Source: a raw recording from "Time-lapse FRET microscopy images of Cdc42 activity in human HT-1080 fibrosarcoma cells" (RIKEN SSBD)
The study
HT-1080 cells carrying a FRET biosensor, Raichu-Cdc42 (11 recordings) or Raichu-Rac1 (8), were replated on collagen-coated glass for about 1 hour and filmed during spontaneous random migration, to relate local GTPase activity to edge protrusion and retraction.

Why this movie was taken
It is one of the Raichu-Cdc42 recordings, not chosen for any event, and may be uneventful. The live cell is in 10% serum with no recorded stimulus or drug. Widefield, 60x oil. Both panels show the same field at the same time. Left, grey: CFP + FRET emission, the amount of membrane-targeted sensor, not activity. Right: FRET/CFP ratio, reporting Cdc42 activity, blue (1.55) through green and yellow to red (1.99); brightness follows sensor intensity and very dim areas are black. Each panel is 123 µm wide, 0.329 µm per pixel. 121 consecutive frames; the interval is uncertain (archive 10 min, about 1 min more likely), so use frame numbers. Background was subtracted and channels smoothed; bleaching was not corrected, so slow whole-cell colour drift may be technical. Fine speckle is noise; ratios at dim edges or on debris are unreliable.

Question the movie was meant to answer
How, if at all, does local Cdc42 activity relate to movements of the cell edge?

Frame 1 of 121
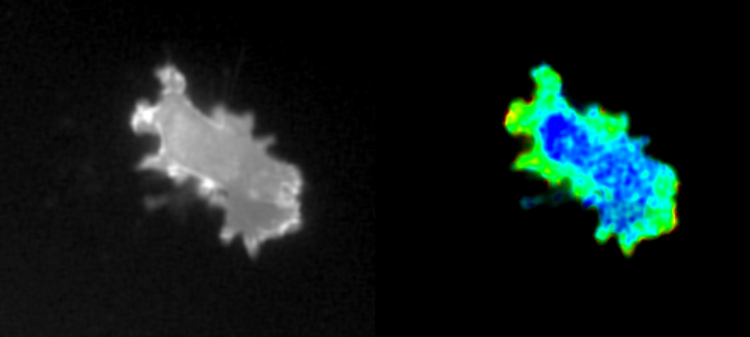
The system is a single HT-1080 fibrosarcoma cell crawling on collagen, where Cdc42 helps decide which parts of the edge build actin. GEFs load Cdc42 with GTP and GAPs switch it off. Active Cdc42 is known to recruit N-WASP, PAK and formins, which drive branched actin, filopodia and polarity, while myosin contraction and adhesion turnover pull other edges in. Raichu-Cdc42 folds when its own Cdc42 is GTP-bound, so its ratio reports the local GEF-GAP balance at membranes. The movie asks whether that balance rises before, during or after edge movement, or is unrelated to it.

The cell is already spread and elongated but has not committed to one front: short lobes and pointed projections surround it, including both ends. Cdc42 activity is low over the cell body, lowest near one end, and higher around much of the periphery. It peaks in a rounded lobe at that end and along the margin of the opposite end. The lobe is also rich in sensor, but sensor-bright membrane could be ruffled or thick, and the outermost rim ratios are less reliable. Fine threads off the flank are probably retraction fibres or filopodia. One frame cannot show which of these active edges are advancing.

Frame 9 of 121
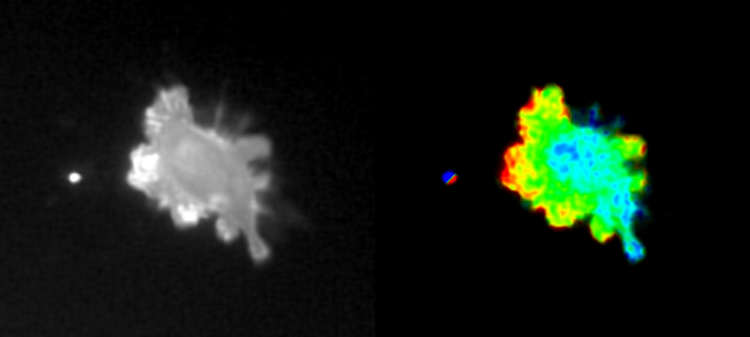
The cell is turning sideways: it drops its long-axis layout and builds a broad front along one flank, with Cdc42 activity following that asymmetry. The two projections at the nuclear end, including the active lobe, withdraw by frame 4 and leave faint fibres, so high activity in frame 1 did not secure a lasting front. A lobe on the opposite flank expands from frame 2 with an active rim; its ratio then declines through frame 7 while it is still extended, and it withdraws at frame 8. Meanwhile sensor-rich, probably ruffling lobes on the new front push outward from frame 4 to 9 with the highest ratios.

The far end's neck narrows by frame 4, but its tip creeps outward until about frame 6. The tip's ratio slides from above the rest of the cell to clearly below it by frame 7, before the tip pulls in at frame 8 and leaves a low-activity stalk by frame 9, probably held by adhesions. Cdc42 thus falls ahead of withdrawal at both sites, although contraction may already be narrowing the neck. By frame 9, small active lobes reappear on the trailing flank, so polarity is not fixed. The body's ratio also jumped between frames 2 and 4, perhaps technically, so within-cell contrast is safer evidence.

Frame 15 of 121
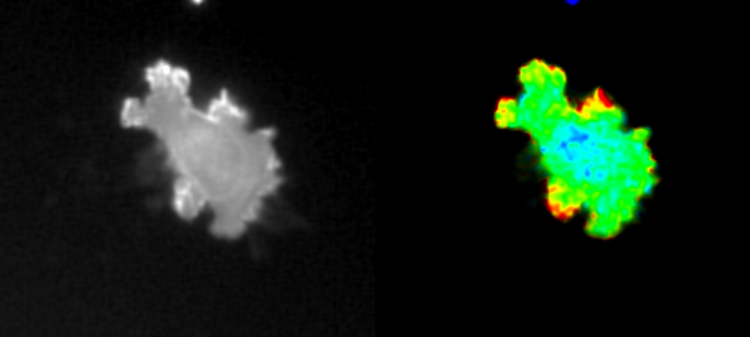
The cell abandons most of its sideways front, so the turn in my last note was transient, and the surviving upper lobe extends roughly back along the old long axis. The stalk detaches by frame 10, leaving a faint remnant. The middle of the front, most active at frame 9, loses its high ratio by frame 12 while still extended. It then withdraws over frames 13 and 14, leaving faint fibres. Here too Cdc42 falls before most of the retraction; lost actin assembly probably lets contraction win, though weakened adhesion could also contribute.

The upper lobe keeps advancing and divides into two active, sensor-rich tips as its neck's ratio falls. A new lobe emerges at frame 14 among the fibres of the opposite flank, already with a high ratio, and another strengthens beside the collapsed front at frame 15. Activity therefore accompanies new protrusions, but one-frame sampling cannot show which starts first. On the former trailing flank, the ratio declines by frame 15 without collapse.

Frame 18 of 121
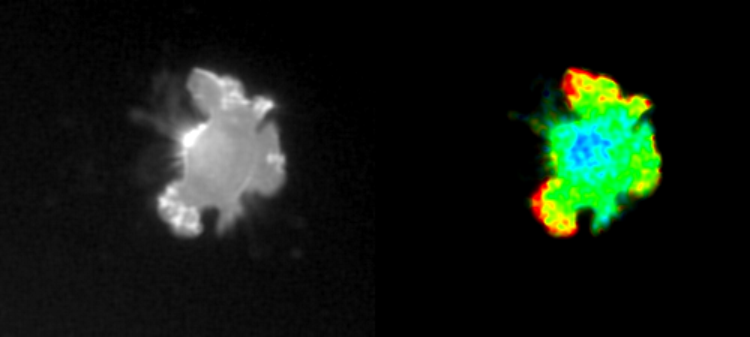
The cell gives up its upper lobe and moves its protrusive effort to neighbouring sites, so that lobe was another short-lived front. Cdc42 activity drops across its larger tip at frame 16 while the tip is still extended. The lobe collapses at frame 17, and by frame 18 only fibres and a sensor-rich, probably folded stump remain. The stump's ratio is unremarkable, so accumulated membrane is not active Cdc42. This is a further case of activity falling before retraction, consistent with lost GEF input or increased GAP activity letting contraction win. The extreme low at frame 17 is less certain, because fast movement can distort ratios.

The adjacent lobe, already active at frame 15, broadens and advances as the old one fails, and the lobe on the opposite flank also enlarges with a high-ratio rim. Competition for shared actin or Cdc42 regulators could link these changes, but that is a guess. The narrow lower projection thins from frame 16 with its ratio largely maintained, falling clearly only as it shortens at frame 18, so no single order fits every retraction.

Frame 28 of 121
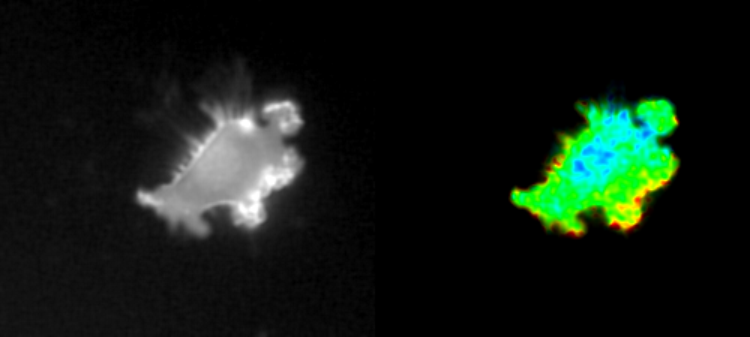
The cell briefly commits to two opposing ends, then gives up that axis and turns its front onto a flank. Up to frame 21 both ends pull outward with high Cdc42 activity, while the flank between them withdraws by frame 20 to low-ratio remnants and fibres. The upper end then loses activity by frame 23 while still fully extended, narrows at frames 25 and 26, and collapses by frame 28, leaving fibres. Cdc42 again falls before retraction, probably as contraction overtakes fading actin assembly. The lower end also dims before it shortens.

Meanwhile the cell rebuilds the withdrawn flank. Small lobes are present at frame 23 with moderate ratios, and their rims become most active from frames 24 to 26 as they enlarge and merge. Cdc42 may therefore reinforce protrusions already under way; in breast cancer cells and mouse embryonic fibroblasts its activity peaks after the edge is moving fastest (PMC10297213). The opposite, fibre-lined flank keeps a raised ratio without advancing, though its thin rim is less reliable, so activity alone does not predict protrusion.

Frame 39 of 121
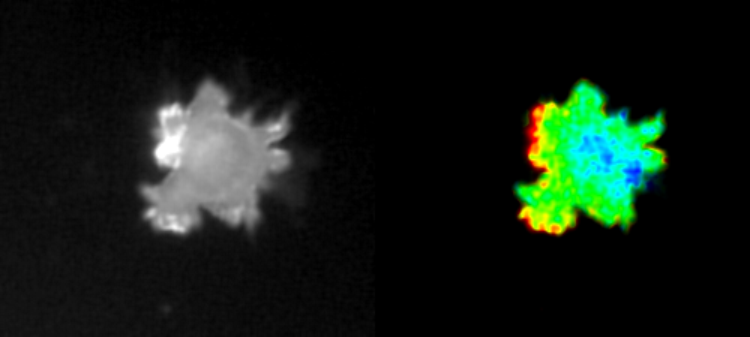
The cell reverses its front, shutting down the newly built flank and raising lobes on the opposite, fibre-lined side. The old flank's lobes merge and spread until frame 34 while Cdc42 activity already fades inside them. Their upper part reaches very low activity at frame 35 while still nearly fully extended, the rest follows by frame 37, and by frame 39 they have collapsed, leaving faint fibres. The upper stump and lower lobe also lose activity before withdrawing. This strengthens the case that Cdc42 inactivation, through GAPs or lost GEF input, often precedes retraction, with contraction probably then taking over.

The fibre-lined flank grows an active pointed lobe by frame 32, then a broader, sensor-rich one that is the most active site at frames 37 and 39. Its raised ratio at frame 28, which I read as unproductive, may have been an early sign of this front. Small active lobes reappear at the collapsed side by frame 39, so this polarity may not last either.

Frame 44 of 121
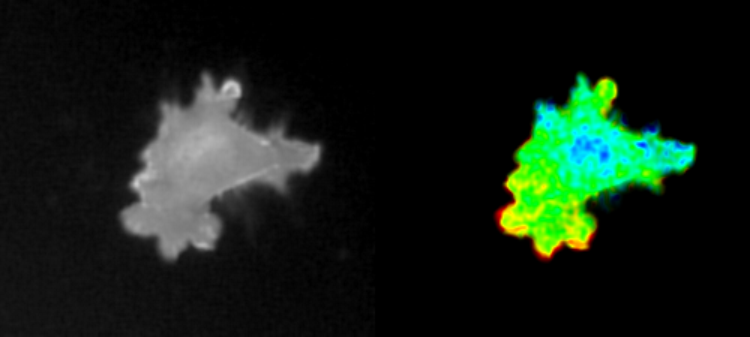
The cell moves its front again, concentrating Cdc42 activity and spreading in the lower lobe of the fibre-lined side. This lobe keeps a raised ratio and an active margin as it broadens and advances several micrometres, while the cleft above it fills in. Sustained GEF input could be supporting actin assembly here. The upper part, the most active site at frame 39, extends little further: its sensor-rich ruffles thin and its ratio falls, leaving short low-activity points by frame 44. High Cdc42 activity there did not secure lasting advance.

The small opposite lobes merge at frame 40 and extend a projection at only moderate ratio, so protrusion does not require the cell's highest activity. That ratio drifts down to the cell average as the projection lengthens, and it drops clearly at frame 44, near full length. The projection tapers at frame 43, but since activity was already easing, the narrowing cannot be placed first. Between these two ends, a moderately active lobe is withdrawn by frame 40, leaving fibres and a concave edge that straightens, probably under tension.

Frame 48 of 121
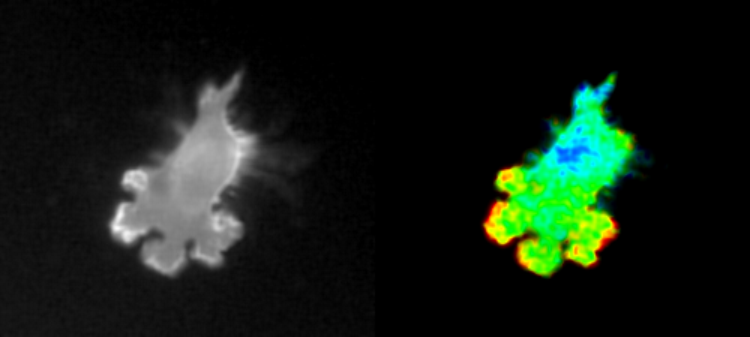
The cell resolves into a front and a tail, with Cdc42 activity concentrated in the advancing lower lobes. The opposite projection, already low at frame 44, falls further by frame 45 while still extended, shortens slightly at frame 46 and collapses by frame 47, leaving fibres. Most of its retraction thus came after Cdc42 fell, probably when contraction overcame its adhesions. The low-activity points on the upper flank withdraw too, by frame 45.

The lower front splits into rounded lobes that push out several micrometres, with deepening clefts between them. Their ratios stay high, especially at the rims, while the cell body remains low, consistent with GEF activity confined to the lobes. The middle lobe's ratio eases by frame 48 without retraction. The upper process is still moderately active at frame 47, then thins to a forked, low-activity tail at frame 48, so the order is unresolved there. A small active patch appears on the sensor-rich collapsed edge at frame 48, possibly a new protrusion or merely folded membrane.

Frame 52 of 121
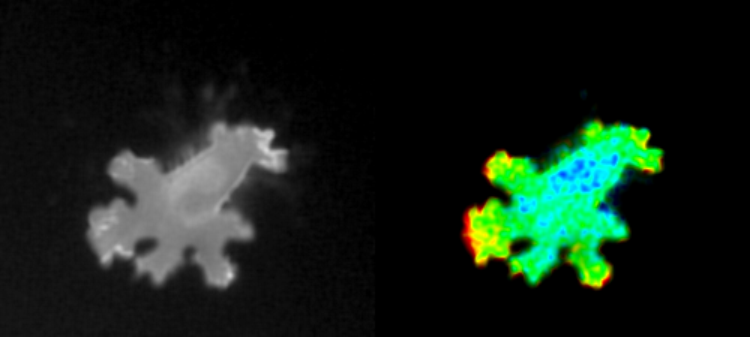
The cell loses its tail and starts protruding again near that end, replacing the front-tail layout with lobes pointing several ways. The forked, low-activity tail collapses by frame 49, leaving faint fibres, so the last of its withdrawal follows low Cdc42 activity. The small active patch on the neighbouring collapsed edge now reads as an early protrusion: it forms a pointed lobe at frame 49, then grows several micrometres outward with an active rim. Cdc42 was therefore raised before most of this advance, perhaps through local GEF recruitment, though folded membrane may have contributed at first.

The lower lobes diverge. The outermost lobe on one flank keeps the highest ratio and advances about 7 µm. The middle lobe and the one on the opposite flank lose activity through frames 51 and 52 while still extended, the latter tapering to a point. The body dims too, perhaps technically, but the sustained lobe beside them argues for local inactivation. Whether they now retract will test the earlier pattern.

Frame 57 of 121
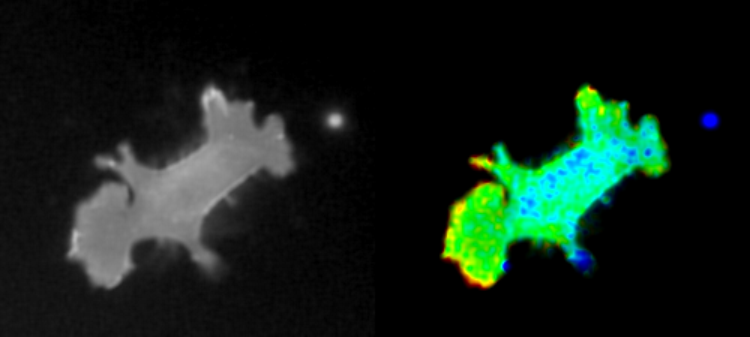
The cell sheds its lower lobes and concentrates spreading at two ends. The middle lobe, already low in Cdc42 activity, stays out through frame 53 and is mostly withdrawn by frame 54; the low-activity point beside it follows by frame 55. Their retraction supports the earlier pattern. The neighbouring lobe loses its active margin from frame 53, then narrows to a tail by frame 57, probably under contraction, though its blurred tip makes the extreme low unreliable.

The outermost lobe keeps a raised ratio as it advances about 7 µm and its ruffles flatten into a broad lamella. A new lobe near the far end shows an active rim at frame 53, before most of its roughly 12 µm advance, consistent with local GEF activation helping start actin assembly.

Two sites break the rule. The lobe between these ends narrows and forks while still active at frames 55 and 56, whereas the far tip holds position despite low activity at frame 55, perhaps through adhesion.

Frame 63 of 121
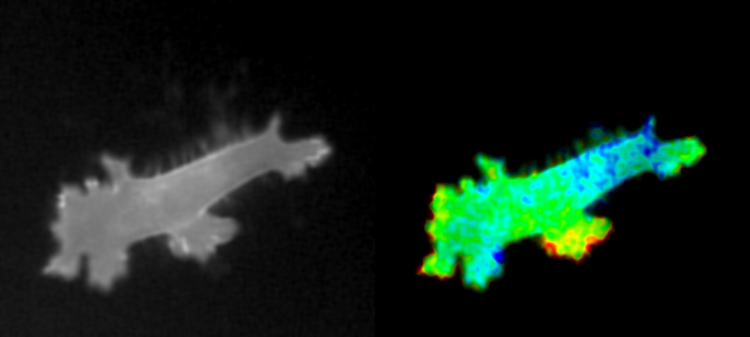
The cell sheds the tail on its lower flank and the upper projection, then rebuilds a front where the tail had been. The low-activity tail collapses by frame 58, leaving fibres. A small lobe emerges there at frame 59 with only a modestly raised ratio, which climbs further at frame 60, before most of its roughly 10 µm of growth; it is the most active site from frame 61. Activity and the first bulge appear together, so Cdc42 may help start this protrusion and then reinforce it, perhaps by positive feedback through GEFs.

The upper projection's ratio, falling since frame 55, is down to about the cell average when it narrows at frame 58. It falls clearly below by frame 60 while still largely extended, and collapses by frame 62, so inactivation does not trail the narrowing here. The neighbouring tip advances about 12 µm at only moderate ratio.

The broad lamella dims and splits into lobes, with activity retained mainly at its outer margin. The fork I called a rule-breaker lost only its less active prong; the active one persists.

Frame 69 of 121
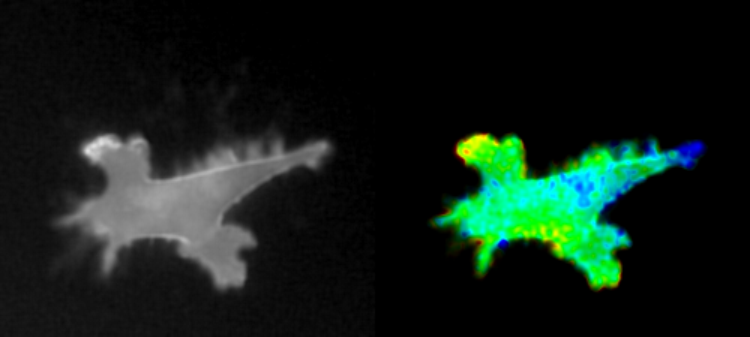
The cell dismantles the broad lamella and moves its spreading to two lobes on opposite flanks. The lamella's least active lobe goes first, shrinking to a stub by frame 65. Its corner lobe narrows at frame 65 while still moderately active, loses Cdc42 activity over frames 66 and 67 while still extended, and collapses by frame 69, leaving fibres. Contraction may thus start the narrowing, with inactivation removing the actin assembly that resists it.

On the upper flank, the base of a small pointed projection gains activity at frame 65, one frame before it swells into a rounded lobe. The lobe then forks, with the highest ratio along its sensor-rich, advancing side. This favours local GEF input preceding most of the protrusion.

The lower lobe advances about 9 µm by frame 66, then stalls as its ratio falls, without retracting yet. The far tip, cut off by a thinning, low-activity neck, turns strongly inactive by frame 68 and only then starts to shorten, perhaps held by adhesions.

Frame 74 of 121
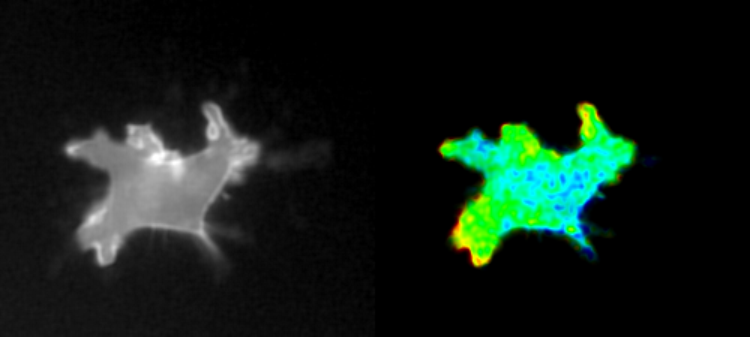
The cell pulls in its far tip and lower lobe and puts new fronts beside or opposite them. The tip, strongly inactive since frame 68, thins at frame 70 and is withdrawn by frame 72, leaving a faint adherent remnant. The stalled lower lobe passes the test set in my last note: its Cdc42 activity keeps falling as it narrows, and by frame 74 it has shrunk to low-activity spikes and fibres. Inactivation, then contraction against the last adhesions, probably explains both.

Near the collapsed tip's base, a small patch gains activity at frame 70, and an active finger then rises about 8 µm over frames 72 to 74. On the opposite lower flank, small projections withdraw at frame 70; a lobe is already highly active there at frame 71, before advancing roughly another 6 µm. Local GEF input may drive both, although the start of the second is unresolved. The forked upper lobe's outer prong narrows at frame 74 as its ratio drops, making it a candidate for retraction.

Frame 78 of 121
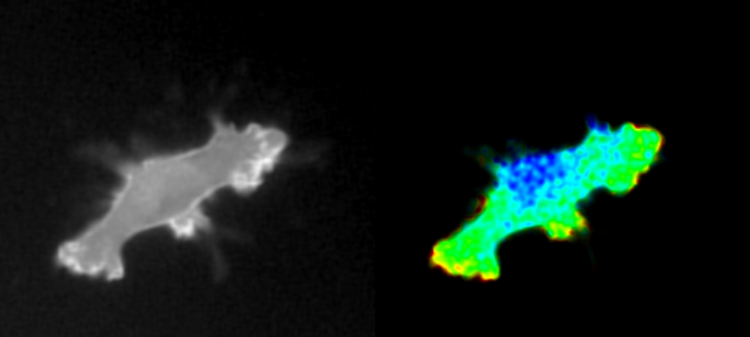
The cell strips projections from both flanks and stretches between two opposing fronts. The forked upper lobe, which I marked as a candidate for retraction, goes entirely: Cdc42 activity eases in its inner prong at frame 75, is low in both prongs by frame 76 while they are still extended, and both have collapsed to fibres by frame 78. The low zone reaches into the adjacent body while both ends stay active, suggesting regional GAP activity or GEF loss rather than bleaching. The active finger was short-lived too: it narrows and loses activity by frame 77 near full length, then shrinks to a stub.

The lower-left lobe and the end whose tip collapsed earlier each advance about 8 µm with active, ruffled margins. The former's highest ratios retreat toward its rim by frame 78, so its advance may soon slow. Along the lower flank, near where the spikes withdrew, the margin is active at frame 76, before a lobe pushes out over frames 77 and 78, consistent with local GEF input helping start protrusion.

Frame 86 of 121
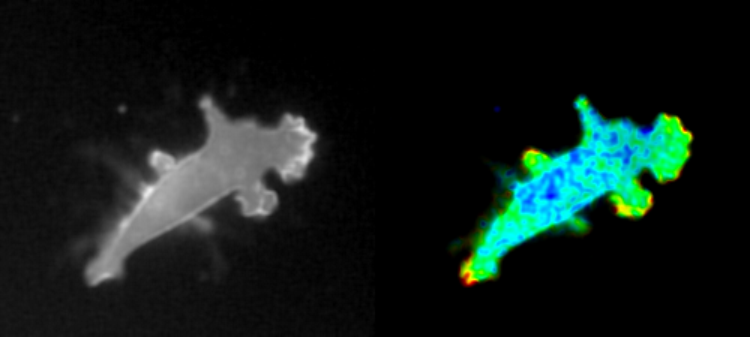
The cell converts its two-front stretch into a front and a narrowing rear, then branches the front. The lower-left lobe stops advancing, as I suspected. Its outer prong loses Cdc42 activity by frame 81 while still extended and withdraws by frame 82; the rest tapers, and this end recoils about 10 µm. Its tip has a high ratio at frame 86, so contraction may be reshaping still-active membrane, though a thin edge is less reliable. The lower-flank lobe's tip turns inactive at frame 82, then shrinks by frame 83.

The opposite end pauses around frames 82 and 83 as its ratio eases, then advances again with an active rim by frame 85. Below it, the margin is active at frame 83 before a rounded lobe grows out, again favouring local GEF input ahead of protrusion.

The formerly quiet upper flank recovers and sends out active lobes by frame 81, but most fade. The largest narrows at its low-activity neck while its tip is still active, suggesting withdrawal may start from the base.

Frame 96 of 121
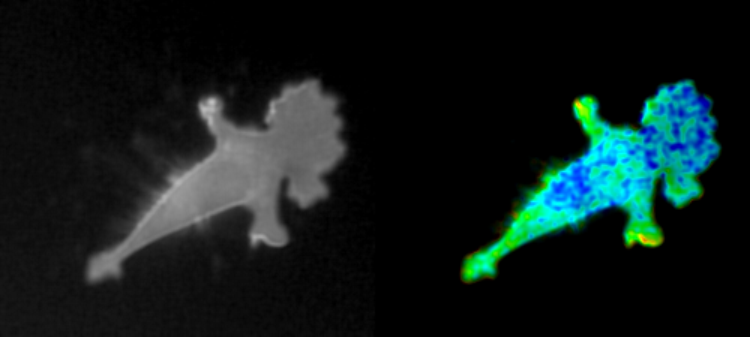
The cell settles into a broad front and an anchored tail, but the front spreads as its Cdc42 activity falls. Its ruffled rim is active through frame 89, then flattens into a lamella whose ratio falls steadily and by frame 96 matches that over the nucleus, among the lowest in the cell. Its outer edge stalls by about frame 93, yet its upper margin gains about 4 µm more. Actin already assembled, or Rac1, may sustain this; earlier cases suggest retraction could follow.

The tail end brightens at frame 88, so its earlier high ratio was probably real, then narrows as activity eases, its tip staying in place, presumably adherent. An upper-flank lobe grows until frame 92, when its activity has begun to ease; it narrows at frame 93 as the ratio falls further, is inactive and shorter at frame 94, and has collapsed to fibres by frame 95. Its neighbour withdraws to an inactive point at frame 88, then regrows as an active finger. The lower lobe lengthens on a thinning neck, and its tip's activity rises again at frame 96 without clear further advance.

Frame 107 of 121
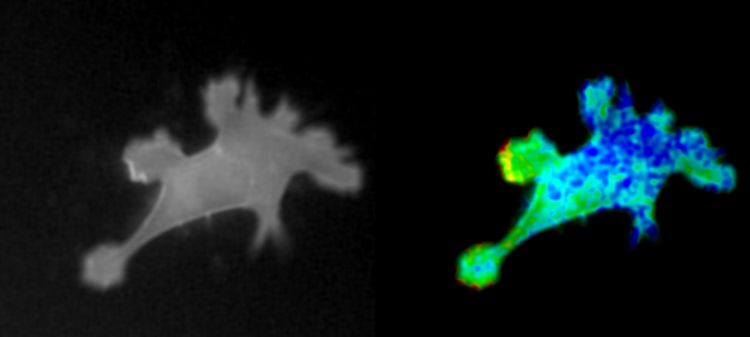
The cell dismantles its broad front and rebuilds spreading along the upper flank. The lamella I flagged as vulnerable stays largely extended at frame 98 despite low Cdc42 activity. Its upper part becomes more inactive over frames 100 and 101 and is largely withdrawn by frame 103, leaving fibres. This supports loss of Cdc42-driven actin assembly before contraction wins. Its outer corner regains moderate activity at frame 101 and survives as a lobe, suggesting local GEF input can rescue part of a failing front.

On the fibre-lined flank, a small lobe, active when first clear at frame 99, becomes the most active site and grows more than 10 µm by frame 107. Activity thus precedes most, though not demonstrably the start, of this advance. The lower lobe, whose tip brightened at frame 96, advances about 6 µm by frame 99, another case of activity rising first. One of its prongs turns inactive and shortens at frame 101, and the rest eases before thinning to an inactive fork at frame 107. The neighbouring upper lobe dims while still extended, so may retract next. The tail's tip swells with an active rim but holds position, probably through adhesion.

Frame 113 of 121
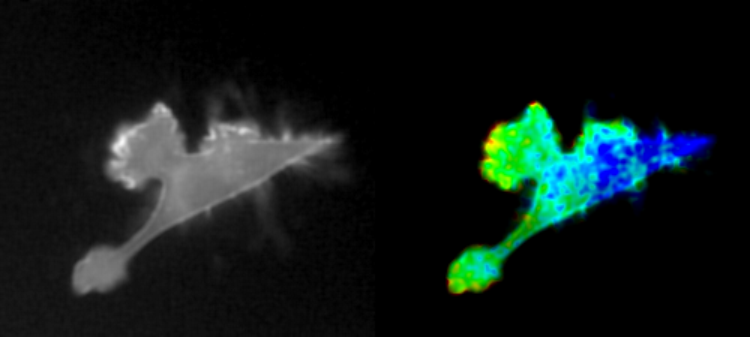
The cell reverses its polarity: the old front becomes a tapering rear, while Cdc42 activity stays high in the fibre-lined flank lobe and the former tail end. The dimming upper lobe retracts as predicted, falling to low activity while still extended at frames 108 and 109, then collapsing to fibres at frame 110. The inactive lower fork withdraws by frame 109. The corner lobe I called rescued gained only a reprieve: its ratio falls from frame 108, and it narrows to an inactive point by frame 113, probably as contraction outlasts actin assembly.

The active flank lobe keeps its high ratio and ruffled rim while pushing out roughly 5 to 8 µm, consistent with sustained GEF input. The tail's swollen tip creeps outward about 3 µm, so it is no longer simply an anchor. On the collapsed upper edge, sensor-rich membrane is still mostly low in activity at frame 110, its ratio rises at frame 111, and a small active lobe grows by frames 112 and 113. Cdc42 may therefore restart protrusion there, although folded membrane blurs the onset.

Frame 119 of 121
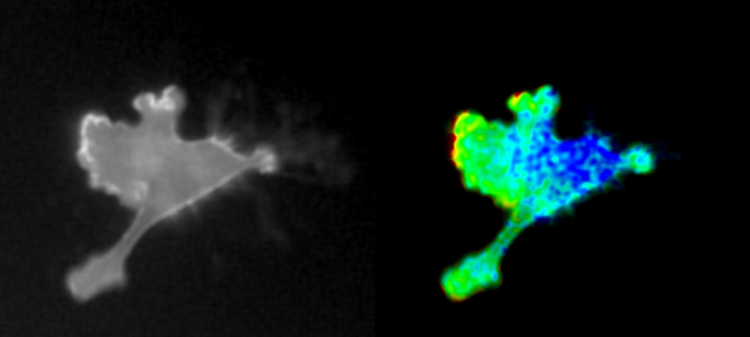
The cell frees its rear and spreads a broad front opposite it, keeping a steep front-to-rear Cdc42 gradient. The inactive point recoils about 25 µm between frames 113 and 114, leaving fibres. This abrupt release suggests tension had built up against adhesions after Cdc42 fell. The fibre-lined flank lobe keeps the highest ratios as it advances about 9 µm and fills the cleft beside the former tail, consistent with sustained GEF input. The former tail end stays active but gains little ground.

The restart on the collapsed upper edge fails: its two small knobs lose activity over frames 115 and 116, are low at frames 117 and 118 while still extended, and withdraw by frame 119. At the recoiled corner, the ratio is modestly raised at frames 115 and 116, before a rounded knob swells at frame 117; it could be a new protrusion or a bleb. The front's upper lobe extends about 6 µm with an active rim, then forks as its neck narrows and dims, so it may retract next.

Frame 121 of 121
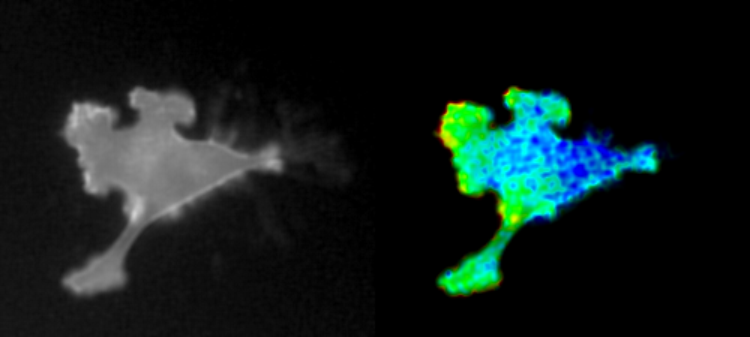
The cell narrows its broad front to one dominant lobe. The upper part keeps high Cdc42 activity and a ruffled margin as it pushes out about 4 to 5 µm, while the ratio falls in the lamella behind and below it. There the edge indents and the lower margin withdraws, opening a cleft beside the stalk, whose sensor-rich base stays active. GEF input may now be confined to these sites.

The upper lobe has not retracted as I suggested. Its more active prong dims by frame 120, while the less active one spreads about 4 µm sideways as its rim rises only to the cell's usual edge level, so protrusion again does not need the highest activity. The knob at the recoiled corner flares into a small fan, more like a ruffling protrusion than a bleb.

Overall, raised Cdc42 usually accompanies new fronts, and its loss often precedes most retraction, but exceptions in both directions suggest adhesion, contraction and probably Rac1 also decide edge movement. This correlation cannot establish cause.

